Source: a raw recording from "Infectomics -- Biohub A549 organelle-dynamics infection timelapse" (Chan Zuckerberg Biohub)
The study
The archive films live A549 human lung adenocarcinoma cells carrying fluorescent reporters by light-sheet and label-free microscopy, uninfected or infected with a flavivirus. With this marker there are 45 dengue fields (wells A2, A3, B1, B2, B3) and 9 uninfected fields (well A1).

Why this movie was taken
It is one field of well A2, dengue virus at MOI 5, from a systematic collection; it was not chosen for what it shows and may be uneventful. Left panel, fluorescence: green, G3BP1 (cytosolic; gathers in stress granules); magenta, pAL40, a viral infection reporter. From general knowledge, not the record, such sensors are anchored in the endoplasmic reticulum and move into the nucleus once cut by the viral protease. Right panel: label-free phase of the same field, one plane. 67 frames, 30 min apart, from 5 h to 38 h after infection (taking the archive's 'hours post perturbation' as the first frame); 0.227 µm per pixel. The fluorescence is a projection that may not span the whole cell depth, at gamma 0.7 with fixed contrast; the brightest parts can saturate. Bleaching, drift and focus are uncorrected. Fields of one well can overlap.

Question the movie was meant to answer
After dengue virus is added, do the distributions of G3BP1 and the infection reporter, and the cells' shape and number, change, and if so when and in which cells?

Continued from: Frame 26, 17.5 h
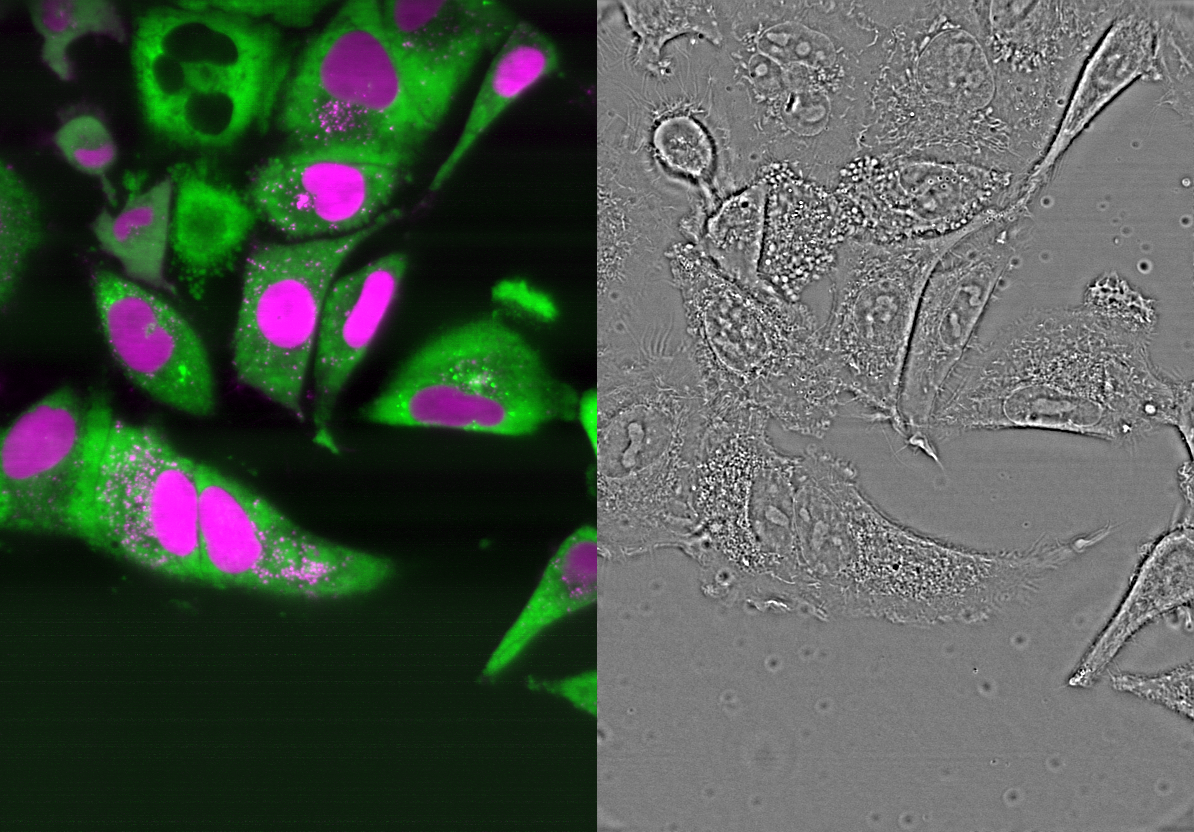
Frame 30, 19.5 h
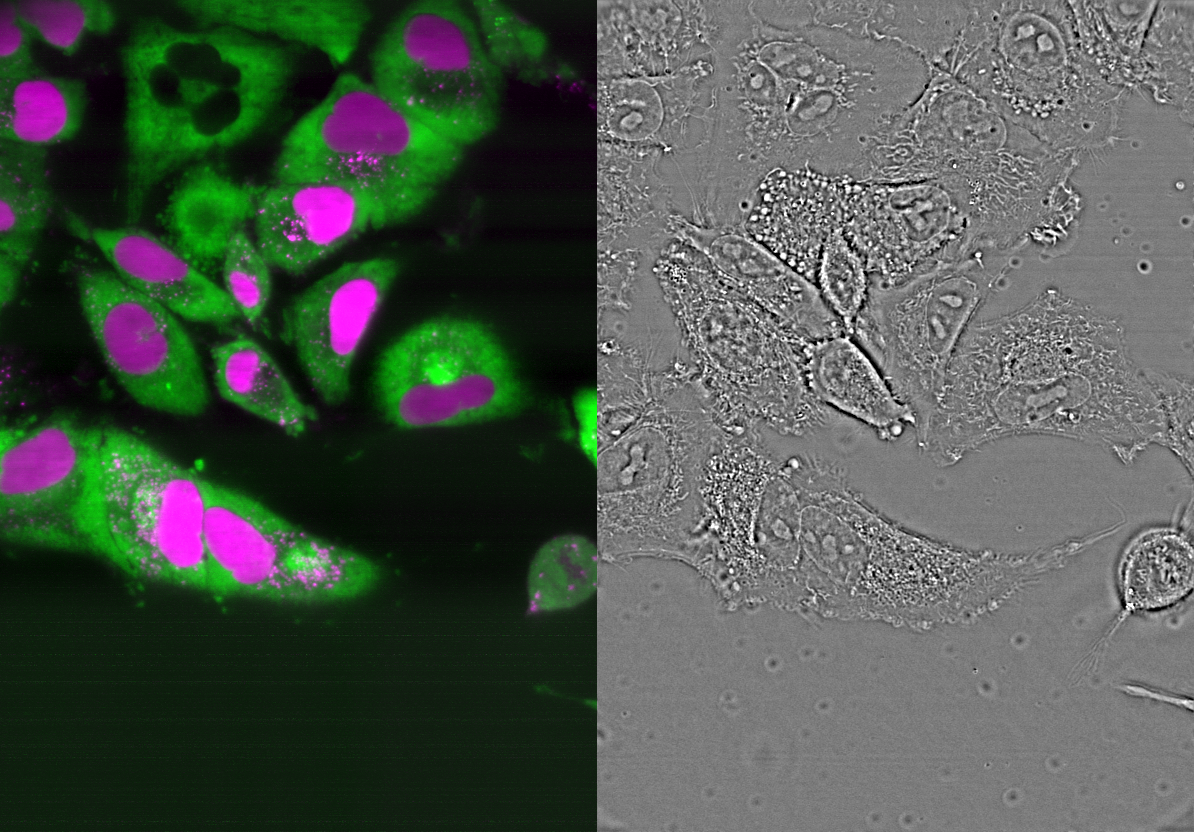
Strongly sensor-positive cells keep dividing. The triangular cell, directly below the one with the notched bright nucleus, rounds up by 18.5 h, spilling its nuclear sensor through the cytoplasm. It is two cells by 19 h, and by 19.5 h the spreading daughters hold sensor again in small nuclei. The lower-right cell has rounded by 19.5 h with sensor dispersed, so it is probably in mitosis too. The left-edge cell's daughters stay linked by a thin bridge until about 19 h. The upper nucleus is now brighter, possibly because that daughter is more compact or inherited more sensor or viral material.

G3BP1 now gathers beside the nucleus of the right-hand G3BP1-rich cell, bright from 18 h and still present, and more diffusely in the lower pair. These could be merging stress granules or G3BP1 drawn to a perinuclear viral replication area, though cell thickness may add signal. In the lower-left cell, the foci multiply until about 18.5 h, then mostly fade, again supporting reversible condensation.

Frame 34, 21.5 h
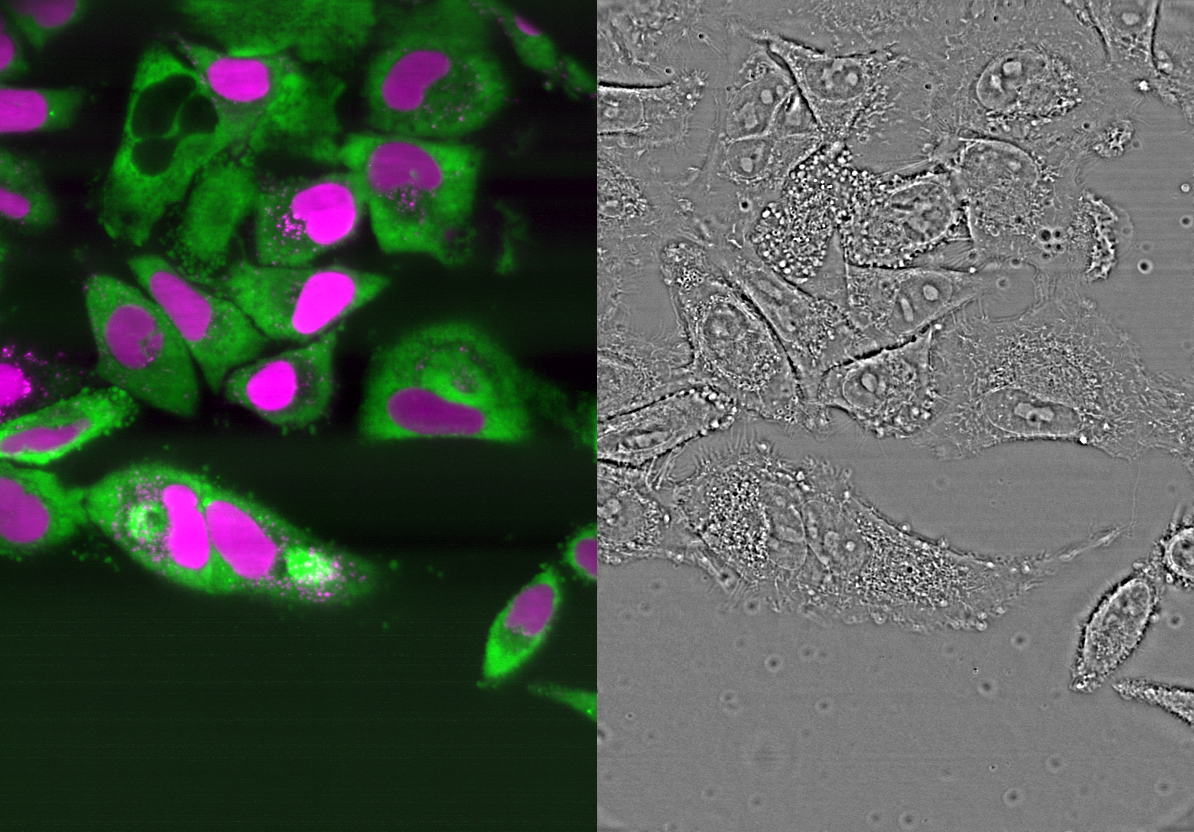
Sensor-positive cells still complete division and spread, while G3BP1 is reorganised locally in a few cells. The lower-right cell has divided by 20 h and sensor is back in its daughters' nuclei, confirming mitosis. The triangular cell's daughters separate as the upper one migrates rapidly toward the multinucleate cell. A thin, straight tether, probably an intercellular bridge, links it to its sister until 21 h and is gone by 21.5 h. Both nuclei enlarge and brighten as import resumes, though new cleavage may contribute.

In the lower pair, G3BP1 condenses into a compact mass in the right cell and a hollow ring in the left, both within granular cytoplasm beside the nucleus. The right-hand G3BP1-rich cell forms an arc that has faded by 21.5 h. A ring is hard to explain by thickness alone, so G3BP1 may surround a replication area or the Golgi–centrosome region.

The apparently anucleate cytoplast survives ten hours after division, but is packed with vesicles and fringed by G3BP1-filled beads. It is probably deteriorating without new transcription.

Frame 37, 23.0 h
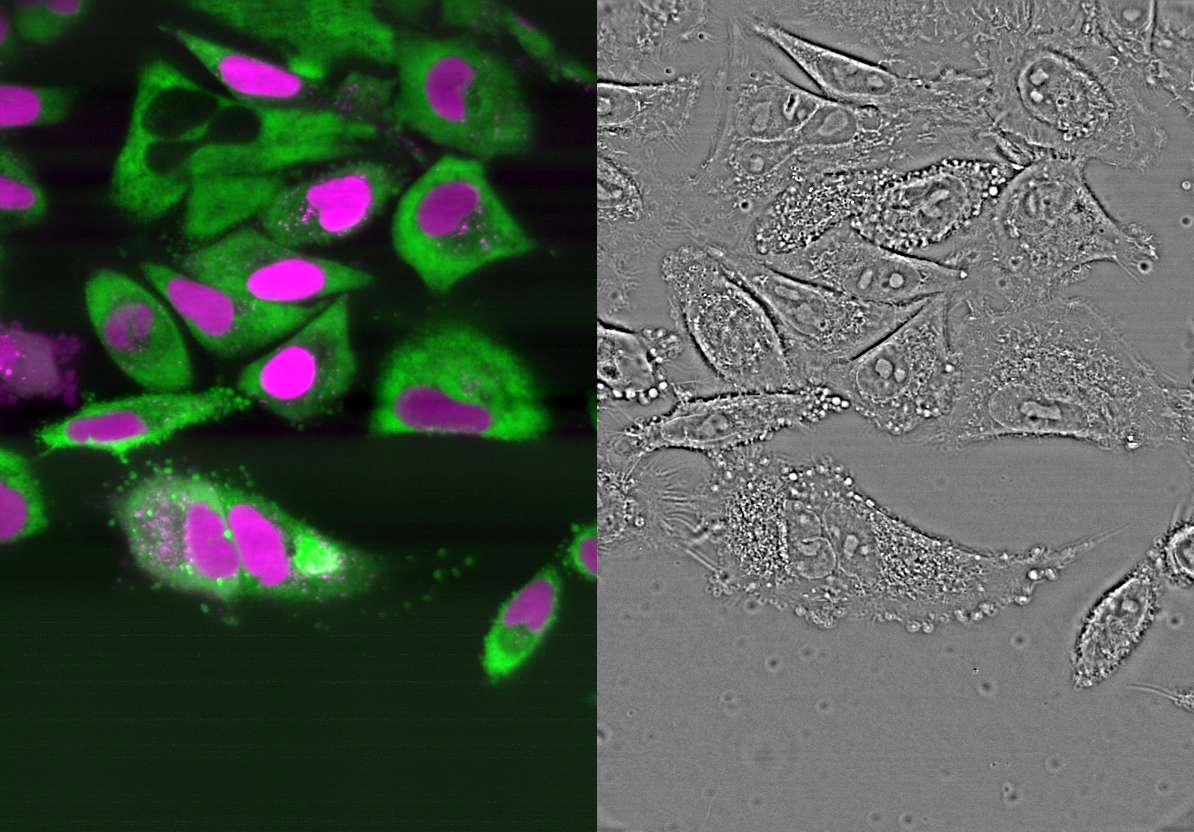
The left cell of the lower pair is losing its internal organisation, probably from late infection damage or early death. Its G3BP1 ring becomes a filled, rounded mass at 22 h and is gone by 22.5 h. G3BP1 fades from the cytoplasm but remains in peripheral blebs, while diffuse sensor rises outside the nucleus. Its nucleus is dimmer by 23 h, so cleaved sensor may be leaking out. Such rapid loss makes a stable G3BP1 shell around a replication area less likely. The right cell keeps its compact mass, showing that even these neighbours differ.

The sensor-rich cell at the left edge rounds by 22.5 h, with sensor spread throughout, then blebs vigorously at 23 h, its sensor dimmer and filling the blebs. Failed or ending mitosis and apoptosis both fit; the field edge hides part of it.

Most other cells keep sensor in intact nuclei, so damage remains cell-specific. The cytoplast persists with fewer G3BP1 beads, weakening my suggestion that it was steadily deteriorating.

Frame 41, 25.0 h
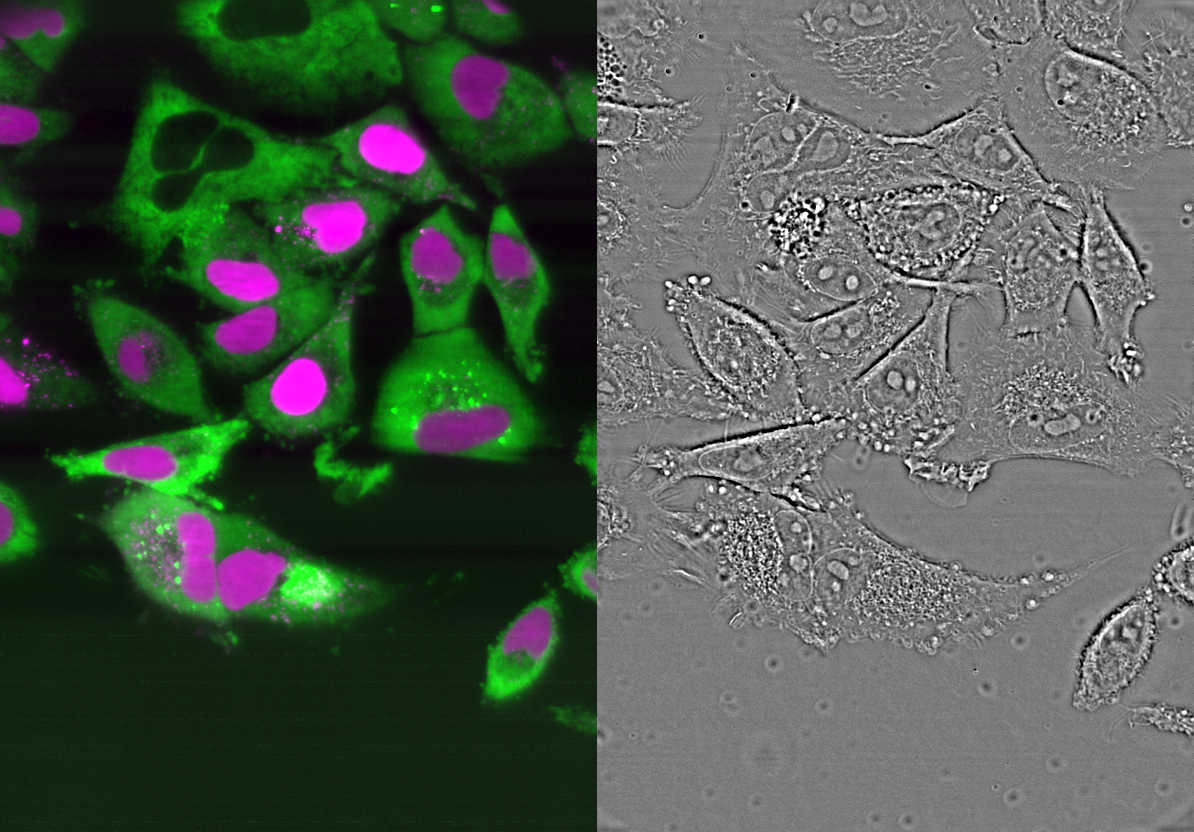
The right-hand G3BP1-rich cell switches into a clear granule state. Its G3BP1 is free of discrete foci through 24 h, then scattered bright bodies appear within 30 minutes and, by 25 h, lie mostly near the nucleus. This speed fits stress-granule condensation after an abrupt stall in translation. Its nuclear sensor was already raised for hours, so a late trigger such as PKR sensing viral RNA is plausible but unproven.

Directly above it, a sensor-positive cell shows metaphase-like chromosomes at 24 h. It has two daughters by 24.5 h, and by 25 h both have spread with sensor back in their nuclei.

The cytoplast contracts after 24 h, then collapses into a vesicle-packed remnant by 25 h, some 14 h after division, so deterioration was the better reading after all.

A spread cell with bright nuclear sensor now occupies the blebbing cell's place at the left edge, favouring mitotic exit over apoptosis. In the lower pair, the left cell survives and regains G3BP1 foci, so its damage is not yet terminal; the right nucleus dims.

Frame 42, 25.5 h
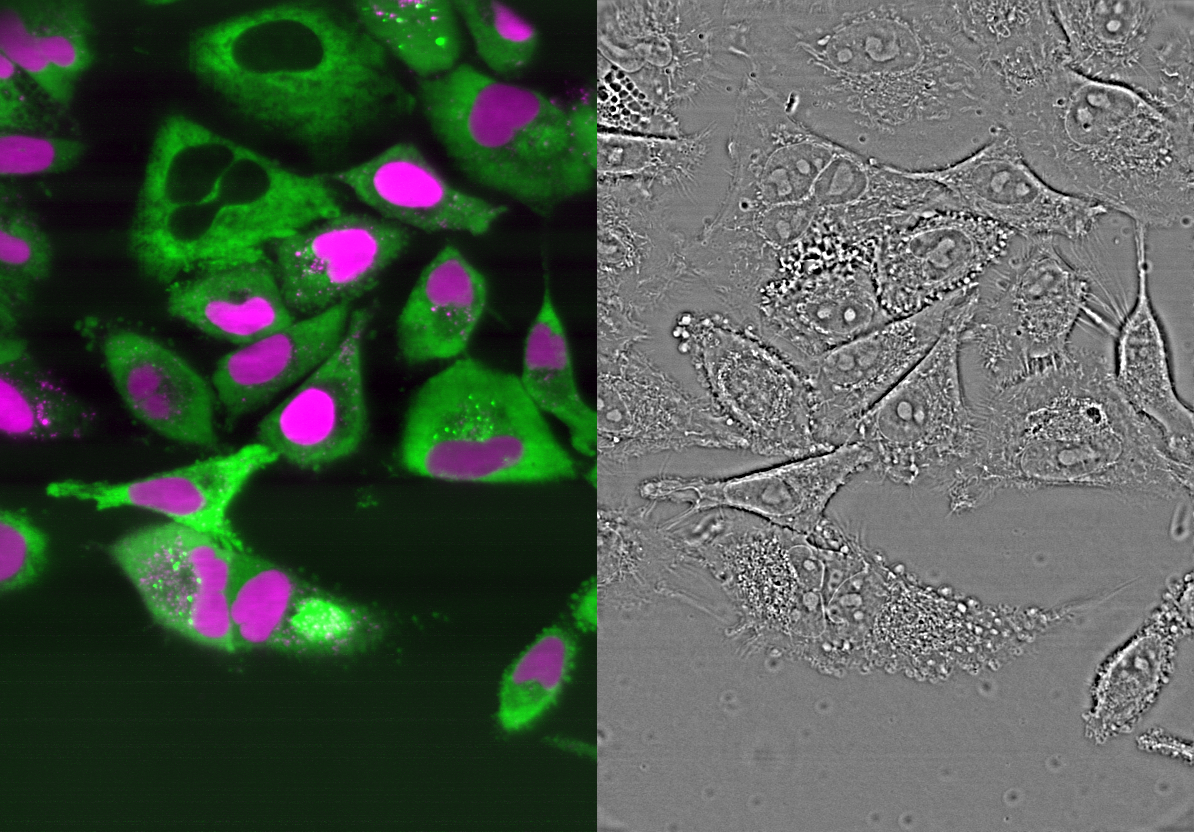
The right-hand G3BP1-rich cell remains in its granule state, but the granules are being redistributed. Those that lay along the ends of the nucleus are gone, and numerous foci, as sharp as before, now cluster above it while diffuse G3BP1 persists. That fits inward transport and fusion or exchange between granules rather than recovery of translation. Its nuclear sensor is unchanged, so the change in condensation does not track the protease readout. A sensor-positive cell coming into view at the top edge also carries bright G3BP1 bodies.

The two daughters above it separate. The right one moves away and draws out a long thin process, while the left withdraws from the G3BP1-rich cell, leaving straight fibres, probably retraction fibres or a remaining bridge.

The cytoplast remnant's vesicles now lie against or over the neighbouring sensor-positive cell, whose nucleus is newly indented beside a round space lacking G3BP1. That cell may be engulfing debris, though simple overlap or a vacuole of its own would also fit.

In the lower pair, the right cell keeps its compact G3BP1 mass, and blebs still crowd its margin, suggesting continuing stress. Its nucleus retains sensor, so there is no sign of rupture.

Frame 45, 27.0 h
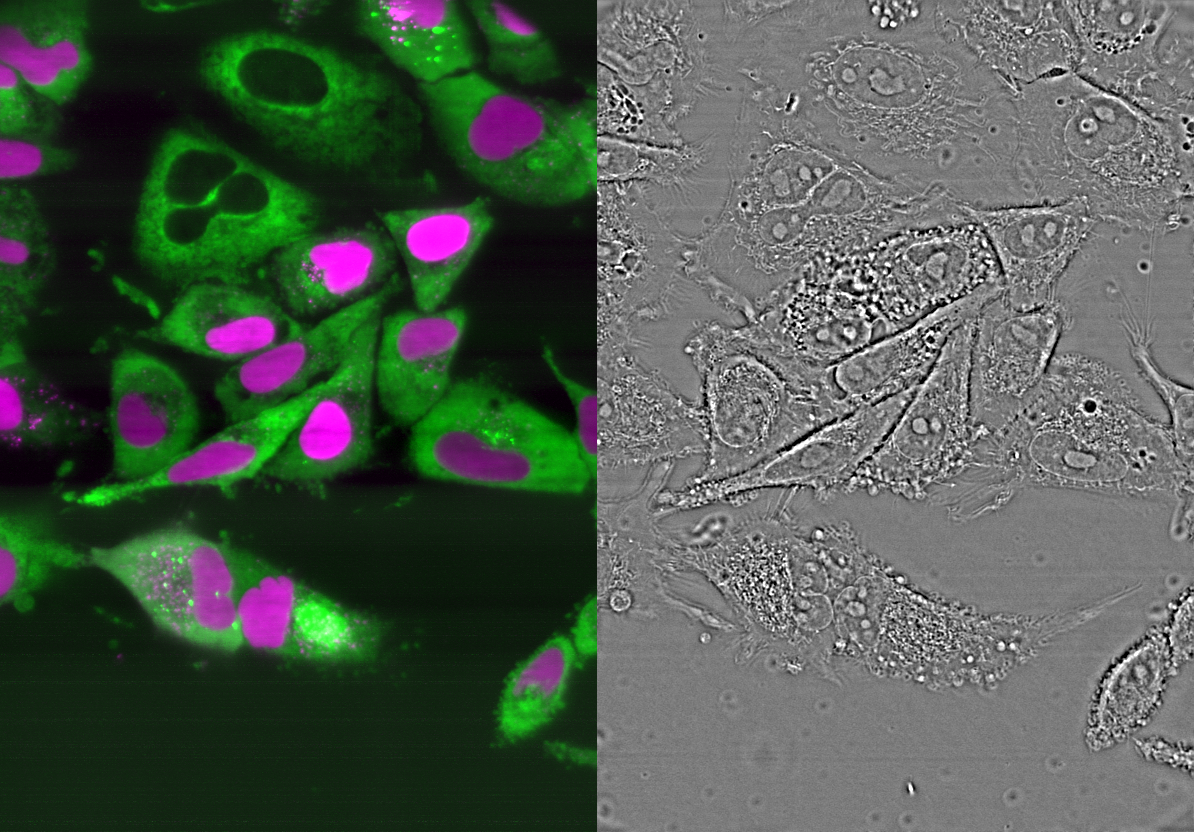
The right-hand G3BP1-rich cell stays in one sustained granule episode rather than recovering. Its foci spread around the nucleus at 26 h, stay numerous at 26.5 h, then thin into a fainter perinuclear cluster by 27 h, without a foci-free frame in between. A prolonged block of translation initiation, now perhaps easing, would fit. The cell at the top edge, which a shift of the view rather than its own migration has exposed, shows larger G3BP1 bodies beside a sensor-positive nucleus, a second strong candidate for infection-linked condensation. Most other sensor-positive cells still lack prominent foci.

The recent daughters remain joined by a straight tether at 26 h, which is gone by 26.5 h, favouring late abscission or rupture of an intercellular bridge. The cell above the lower pair releases its contact and stretches along the neighbouring bright-nucleus cell.

The indented nucleus beside the cytoplast debris smooths out, making transient compression likelier than a lasting vacuole. In the lower pair, the right nucleus becomes lobed but retains sensor, and the compact G3BP1 mass persists.

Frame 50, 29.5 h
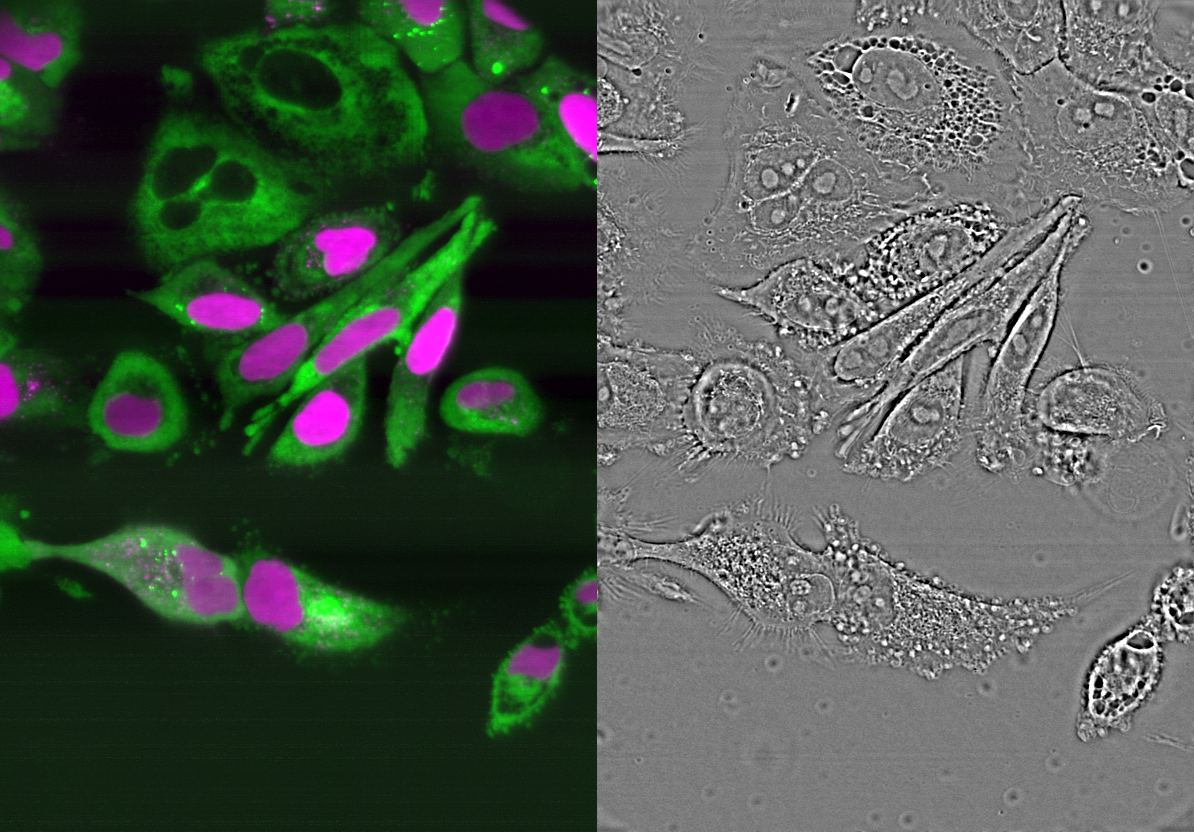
The right-hand G3BP1-rich cell dies by apparent apoptosis. At 27.5 h it is still spread, with G3BP1 gathered beside an intact nucleus. By 28 h it is a ball of blebs with a shrunken, irregular nucleus; by 28.5 h its nuclear sensor is gone, and the remnant then swells into a pale balloon and loses G3BP1, fitting secondary membrane rupture. Its three-hour granule episode thus ended in death, so it may have marked mounting stress, though this sequence does not show that condensation or infection caused it. The cell above moves beside the remnant and then rounds there, so it is not a recovered victim.

The large, sensor-poor upper cell fills with vacuoles from 29 h, leaving G3BP1-free pockets by 29.5 h. The lower-right cell does likewise, its vacuoles confining G3BP1 to thin strips. Swollen ER or endosomes are possible; only the second cell has a usable infection readout.

A sensor-positive cell beneath the multinucleate one gains small G3BP1 foci at 29 h, several already gone by 29.5 h.

